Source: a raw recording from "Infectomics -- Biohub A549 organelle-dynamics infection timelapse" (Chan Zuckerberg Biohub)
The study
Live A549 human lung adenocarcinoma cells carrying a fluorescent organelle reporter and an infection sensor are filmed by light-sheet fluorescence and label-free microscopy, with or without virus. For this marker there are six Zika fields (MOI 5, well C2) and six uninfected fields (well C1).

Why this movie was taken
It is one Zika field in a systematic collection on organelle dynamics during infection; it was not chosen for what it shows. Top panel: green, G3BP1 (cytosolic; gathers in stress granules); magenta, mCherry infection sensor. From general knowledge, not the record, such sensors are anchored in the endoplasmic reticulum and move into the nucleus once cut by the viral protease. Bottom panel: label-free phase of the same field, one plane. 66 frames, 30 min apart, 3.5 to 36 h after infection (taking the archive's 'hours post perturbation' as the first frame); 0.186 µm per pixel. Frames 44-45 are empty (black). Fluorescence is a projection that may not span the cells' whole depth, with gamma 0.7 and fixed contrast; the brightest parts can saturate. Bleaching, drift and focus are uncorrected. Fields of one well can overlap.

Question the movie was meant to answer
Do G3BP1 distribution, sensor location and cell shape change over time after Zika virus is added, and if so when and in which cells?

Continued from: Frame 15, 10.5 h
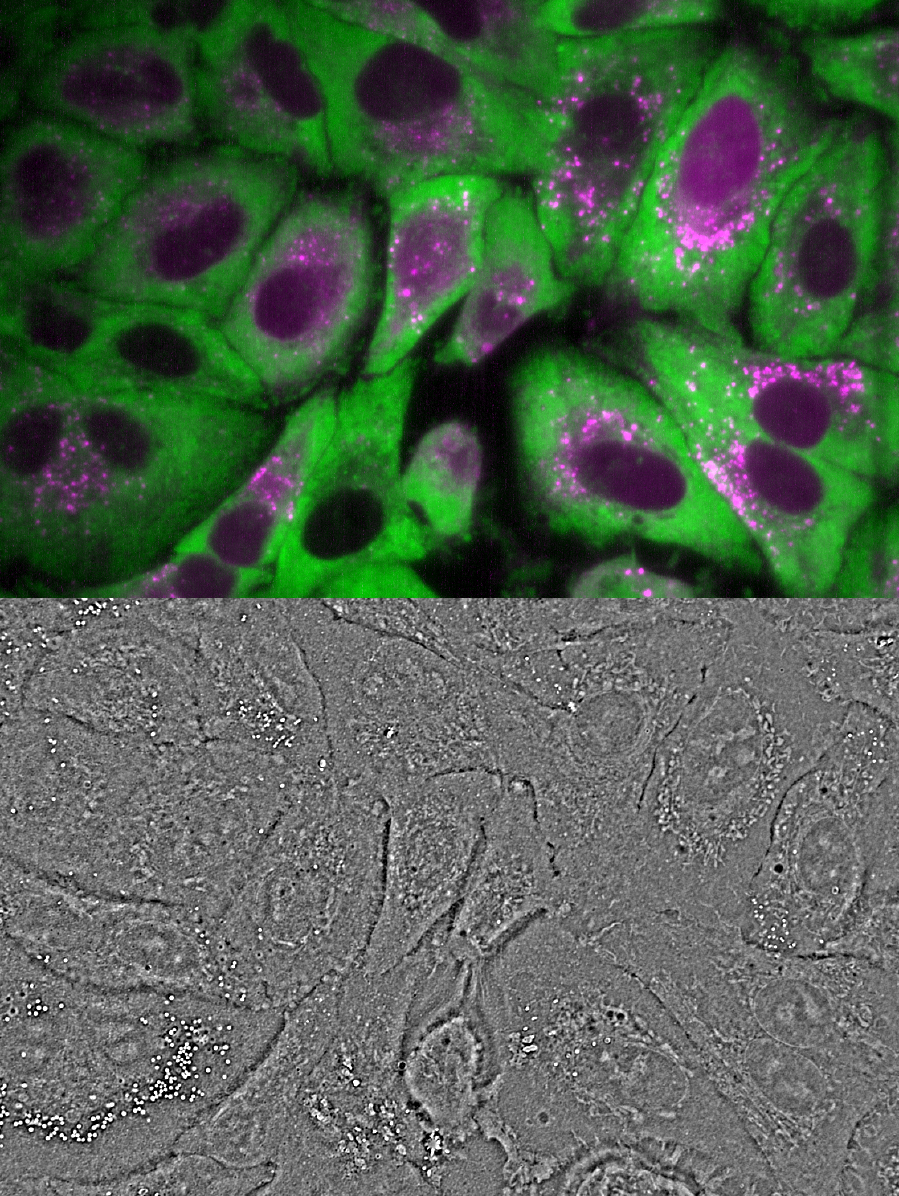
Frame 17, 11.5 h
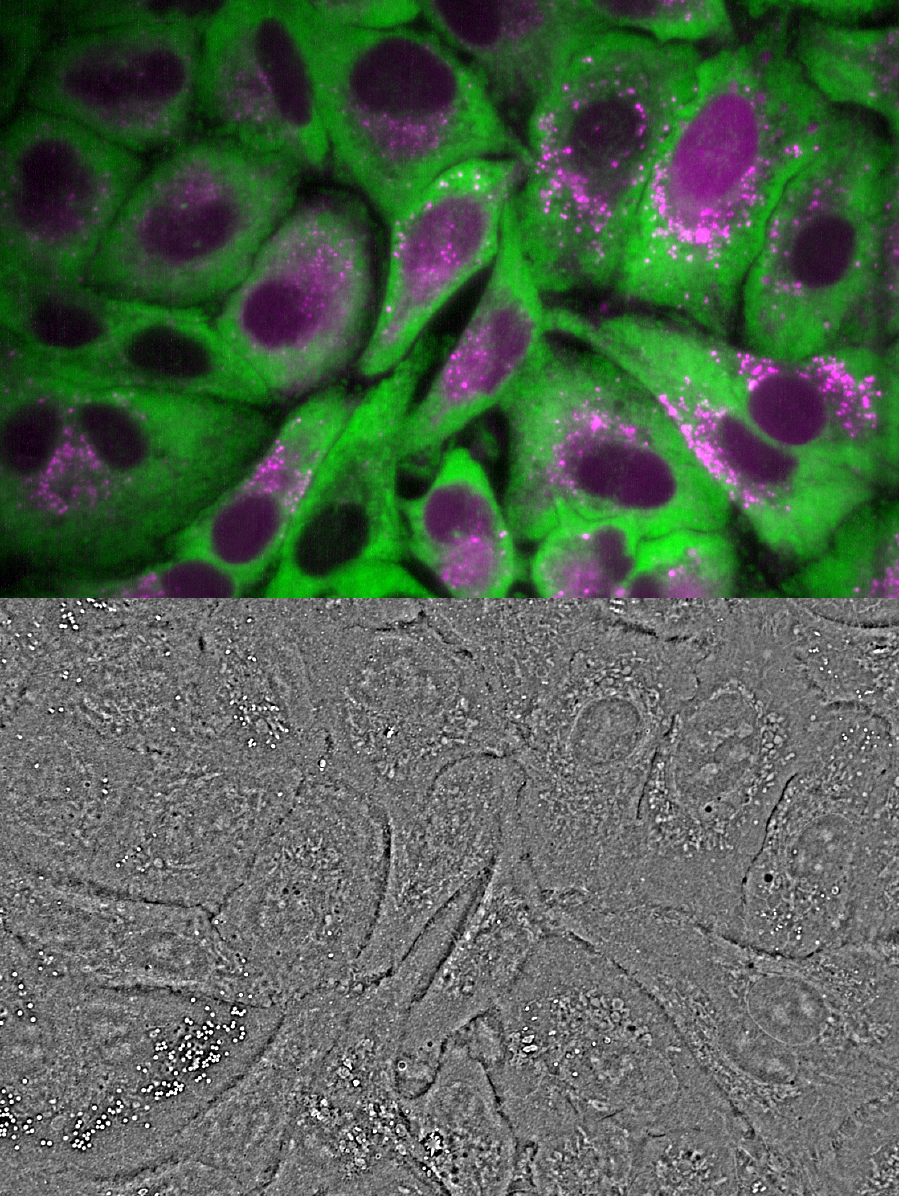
The teardrop cell's two daughters are spreading as they return to interphase, and their growth is closing much of the gap. By 11.0 h each had a tapered end pointing at the other across a small G3BP1-containing patch, which fits the last remnant of an intercellular bridge, although abscission itself cannot be seen. By 11.5 h the upper daughter had stretched into a spindle reaching back into the gap, while the lower one had broadened around a clear nucleus.

The rounded cell at the lower edge was in mitosis: by 11.0 h two adjacent cells had replaced it, and by 11.5 h both had flattened against the large neighbour. One has an indented nucleus, probably still regaining its shape after reassembly. Cells here therefore still divide at 11 h, though whether these particular cells are infected is unknown.

The bright nucleus across the gap keeps gaining mCherry and at 11.5 h is about twice its 8.0 h level, a steady climb that other nuclei do not clearly share. Continuing cleavage of the sensor in this one cell would explain it, probably by viral protease. G3BP1 remains diffuse.

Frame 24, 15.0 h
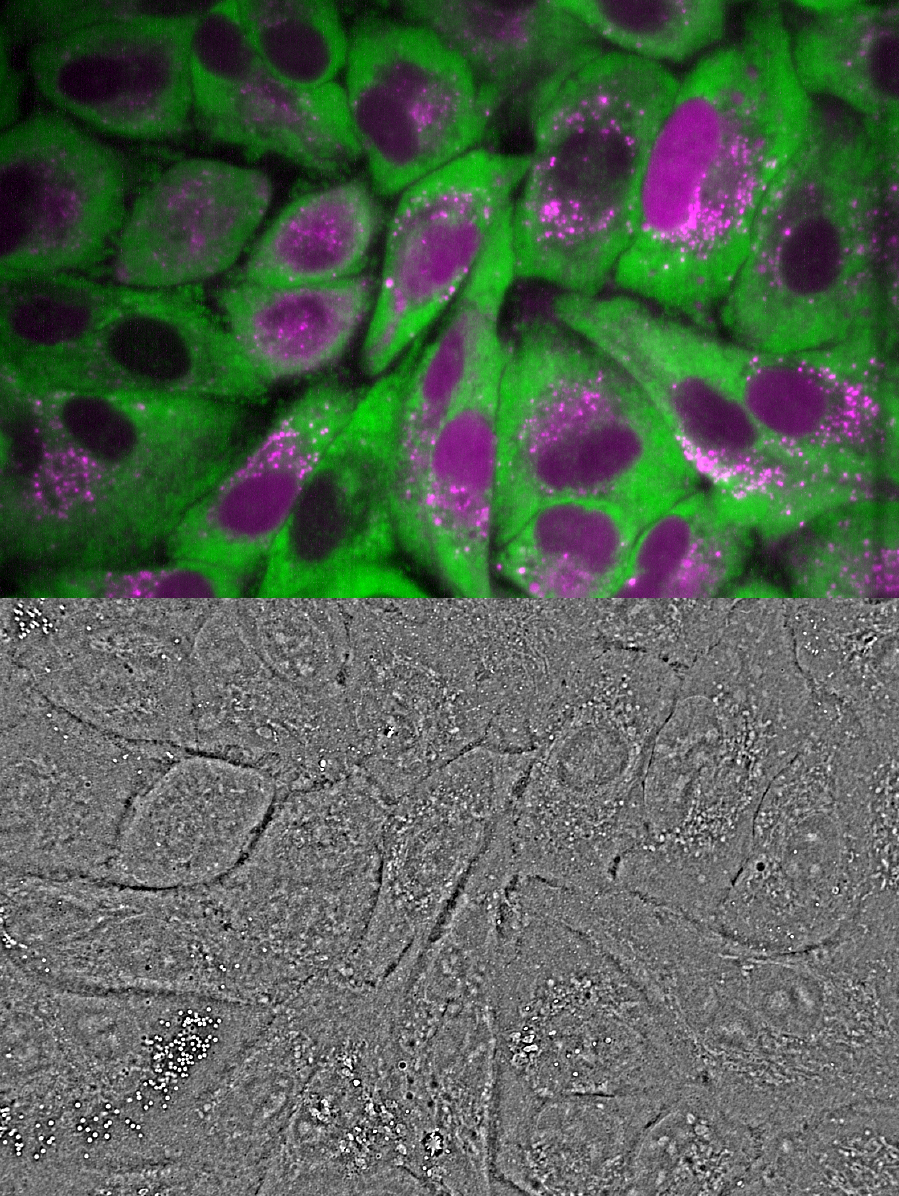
Sensor cleavage now looks likely in the puncta-rich cell across the gap: its nuclear mCherry kept climbing and at 15.0 h is far above that of its neighbours, about 1.4 times its 11.5 h level. Freed mCherry entering the nucleus would explain this, and probably means active viral protease, though non-specific cleavage or reporter overexpression cannot be excluded. The lower teardrop daughter and a few cells at the lower edge show smaller nuclear gains. Other nuclei stay dark, arguing against a uniform imaging change.

Division continues meanwhile. By 13.5 h an upper cell had been replaced by two, while the cell left of the gap rounded up with a central mCherry-poor band, as expected of a metaphase plate; it was two cells by 14.0 h, with nuclei visible by 15.0 h. Its left neighbour is now compact, without a clear G3BP1-free nucleus, and may be entering mitosis.

The teardrop daughters extended alongside each other and closed most of the gap. G3BP1 forms no clear granules, so a rising sensor signal is not accompanied by visible stress granules.

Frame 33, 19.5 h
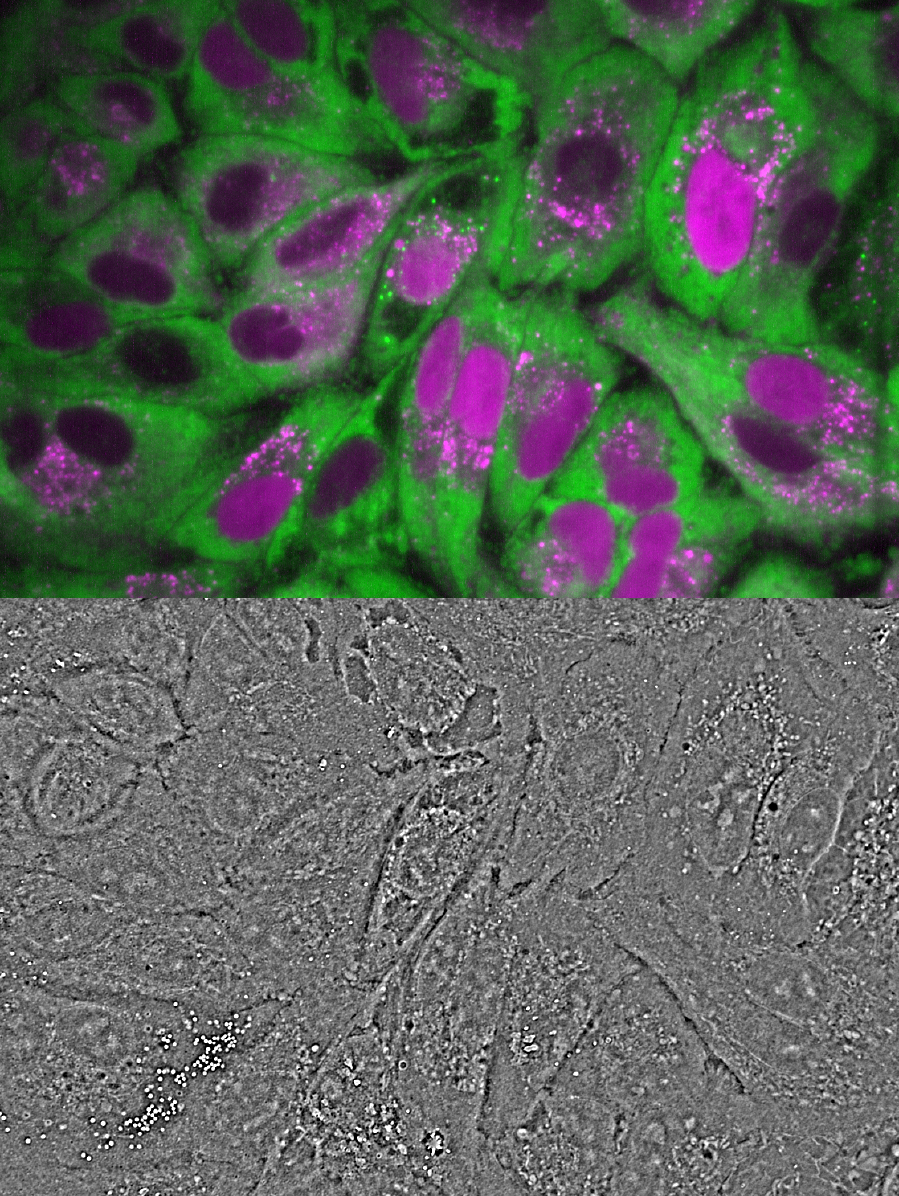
The first clear stress-granule-like response appears in the narrow central cell, whose nuclear mCherry was already raised. Its G3BP1 was smooth through 18.5 h, with a brighter cap beside the nucleus and G3BP1-free spaces opening at its ends from 18.0 h. At 19.0 h dozens of discrete G3BP1 granules filled it and the diffuse signal dropped, as expected when G3BP1 condenses with untranslated mRNA. Viral double-stranded RNA activating PKR could trigger this, though the holes suggest injury too. A G3BP1-poor cell cut by the right edge gained granules in the same half hour. An upper cell's margin has become ragged; a viral cytopathic effect is plausible but unproven.

The rise in nuclear mCherry is spreading. The puncta-rich cell's nucleus kept climbing, and the paired nuclei in the former gap and several along the lower edge and top also brightened by more than the background step seen at 18.5 h. Others stay dark, so timing or level of infection probably differs between cells.

Raised nuclear signal has not blocked division: a cell with a modest rise was round by 17.5 h and two cells by 18.0 h, and both daughter nuclei then brightened. The compact left cell had divided by 15.5 h, confirming mitosis, and another upper-left cell followed by 19.0 h.

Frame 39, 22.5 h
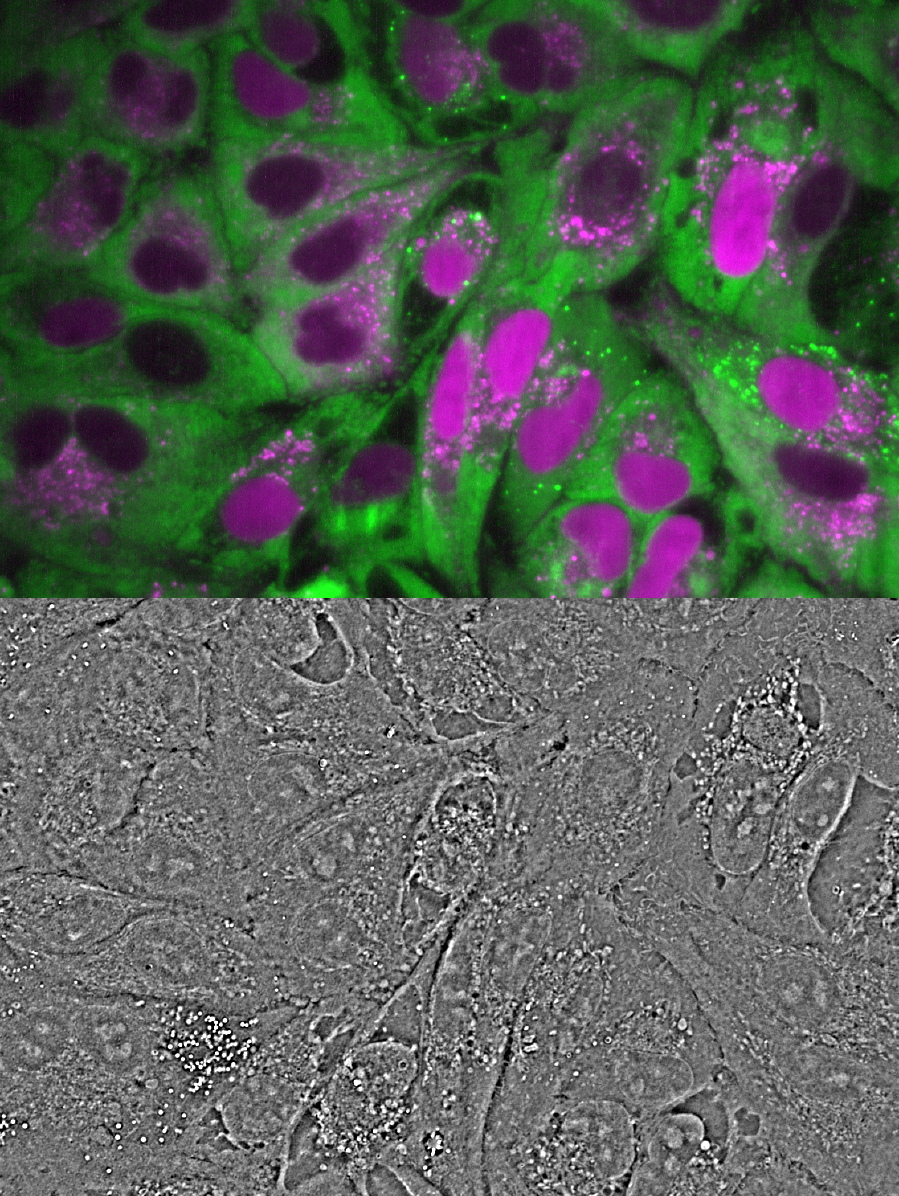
G3BP1 condensation now spreads to more cells, again appearing within half an hour. The cell beside the paired bright nuclei and a bright-nucleus cell toward the right edge, below the one that condensed at 19.0 h, had smooth G3BP1 at 21.5 h and many discrete granules at 22.0 h. By 22.5 h the first cell's granules are fewer while its diffuse G3BP1 remains low, whereas the right cell's are still prominent. The ragged upper cell also has specks at 22.5 h, around a bright G3BP1 patch beside its nucleus. Viral double-stranded RNA activating PKR and stalling translation could explain this, but other stresses could too.

These cells already had raised nuclear mCherry, so in them granules follow the sensor rise. Yet the brightest nucleus and the paired nuclei sit in cells without clear granules, so sensor strength alone does not predict condensation; viral suppression of granules is one possibility, since Zika blocks many arsenite-induced granules in other cells (PMC6613768).

The narrow cell keeps its granules, while its shrinking nucleus and body point to injury as well. G3BP1-free holes, probably vacuoles or retraction gaps, appear around the brightest cell.

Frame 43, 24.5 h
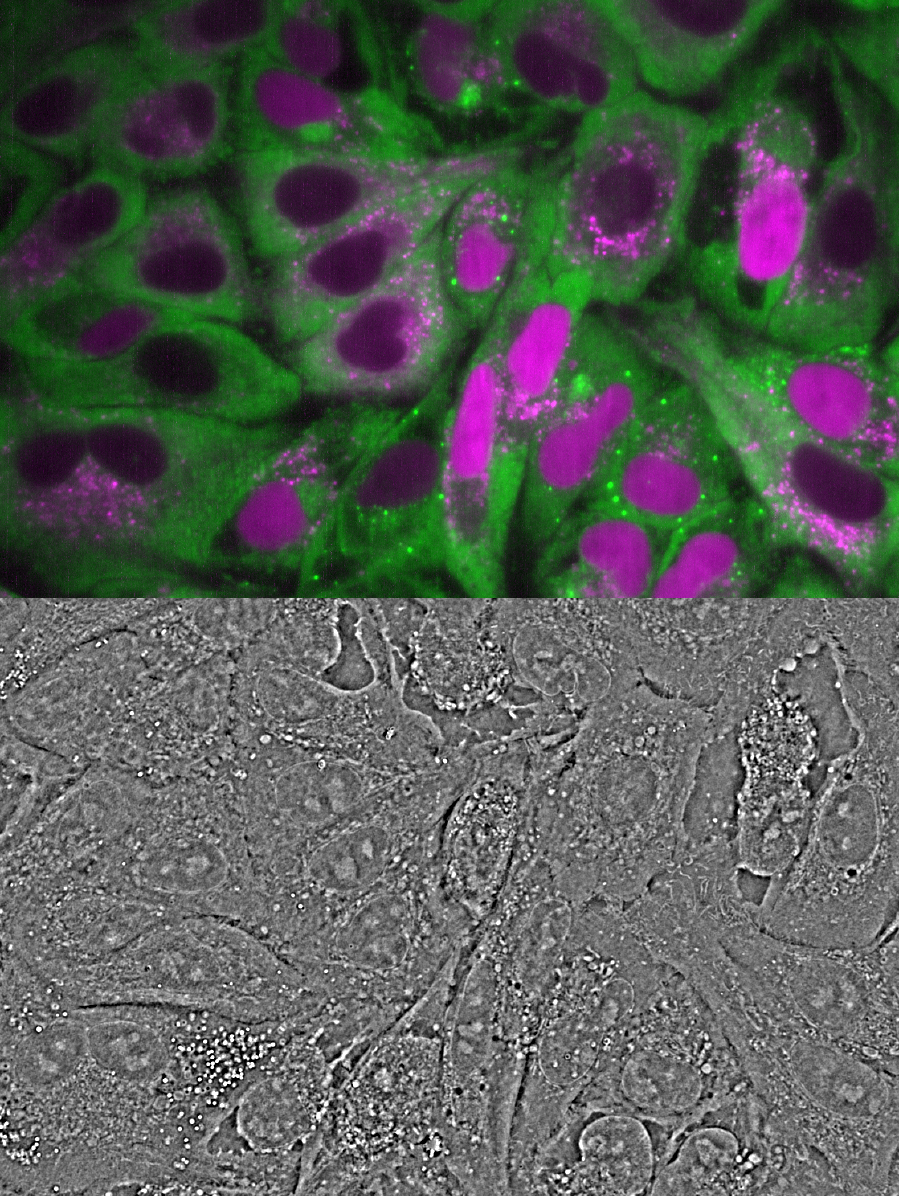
The stress-granule-like response is turning over asynchronously. The right-edge cell kept its G3BP1 granules through 23.5 h, then lost most of their brightness by 24.5 h, consistent with disassembly. The cell below the one that condensed earlier was still largely smooth at 24.0 h but had many granules and less diffuse G3BP1 at 24.5 h. PKR activation and renewed translation, cell by cell, could produce such cycles. Granules also dot a lower cell whose nuclear mCherry is modest but clearly above its near-background level of 11.5 h, so even a weak sensor rise can precede granules.

G3BP1 patches sit beside nuclei in the earlier-granular cell and two upper cells. They may be G3BP1 at clustered replication membranes: Zika replication vesicles gather on one side of the nucleus in A549 cells (PMC13288479), and G3BP1 associates with replication complexes in another cell line (PMC6613768). Large aggregates are also possible.

In the brightest cell, smooth G3BP1-free cavities beside the nucleus merged by 23.5 h, leaving a narrow, granular nuclear column without clear granules of G3BP1. A G3BP1-filled rim remains outside the larger cavity, so swollen vacuoles fit as well as retraction from a neighbour. Neighbours closed most of the space around the injured narrow cell.

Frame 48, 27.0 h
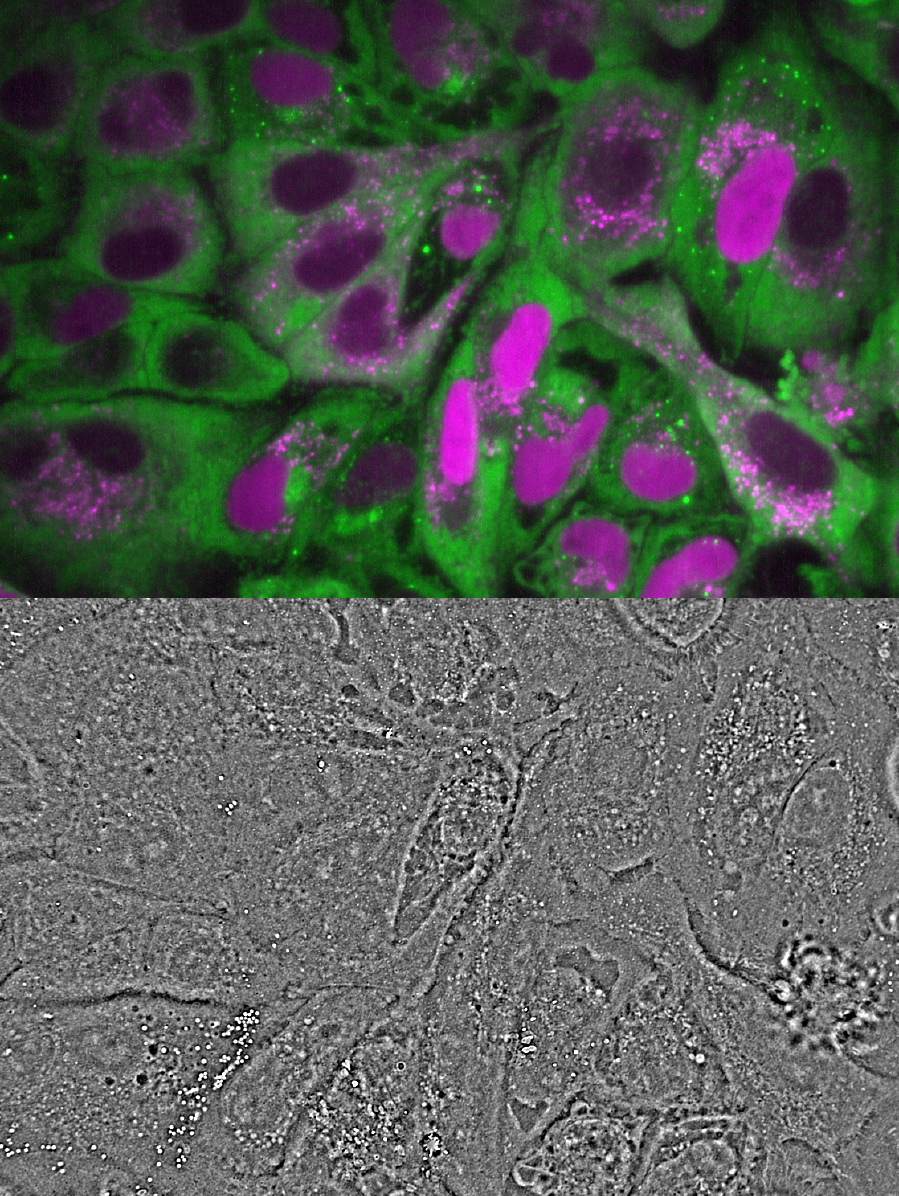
Infected-looking cells now diverge sharply, with one dying and others recovering their spread shape. The right-edge cell, which had made and then lost granules, kept an intact, mCherry-filled nucleus through 26.5 h. By 27.0 h it was a shrunken cluster of blebs with no recognisable nucleus, the first clear death here. Apoptosis fits this blebbing within half an hour, but another lytic death is possible. A lower-edge cell has begun to bleb around a still-filled nucleus.

The brightest cell shows that large cavities can be reversed: those around its nucleus shrank progressively from 24.5 h, and by 27.0 h they had almost gone while small G3BP1 granules dotted its cytoplasm. The narrow cell also stretched into a G3BP1-poor spindle.

The juxtanuclear G3BP1 patch beside the paired nuclei broadened by 26.0 h as a gap opened alongside. In a lower-left cell, a patch now indents the nucleus, favouring a bulky perinuclear compartment, possibly a viral replication site, while the upper-left cell's patch had broken into granules by 27.0 h. Meanwhile, a low-sensor left cell had divided by 26.0 h, and its daughters re-formed mCherry-poor nuclei.

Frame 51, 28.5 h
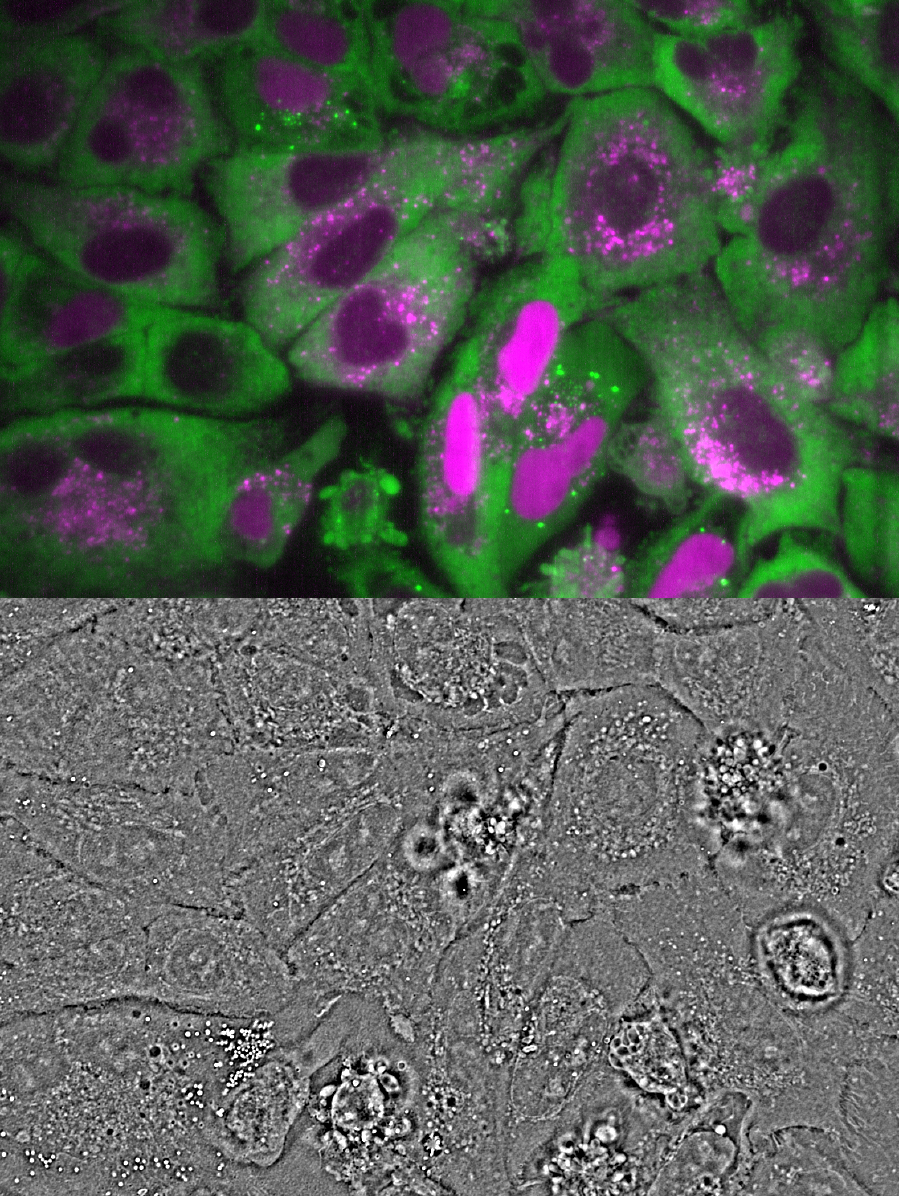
Death is now spreading through the infected-looking cells, with five collapsing in 1.5 h. The brightest cell kept its shape and filled nucleus until 27.5 h. By 28.0 h only blebs and sensor puncta remained, so its recovery, which I suggested at 27.0 h, was only temporary. The narrow cell's nucleus was small and compact at 28.0 h, and the granular cell right of the paired nuclei had a two-lobed one. By 28.5 h both cells were blebbed with no clear nucleus, favouring apoptosis with nuclear condensation. Two lower cells blebbed too, one with only modest nuclear mCherry, so sensor level does not set death order.

The paired bright nuclei remain intact. In the cell beside them, the juxtanuclear G3BP1 patch gave way to many granules at 27.5 h, then fewer, larger ones, consistent with fusion and partial disassembly. That patch was therefore probably not a stable replication compartment. The lower-left patched cell has shrunk and lost its patch. Low-sensor neighbours spread over the brightest cell's space by 28.5 h.

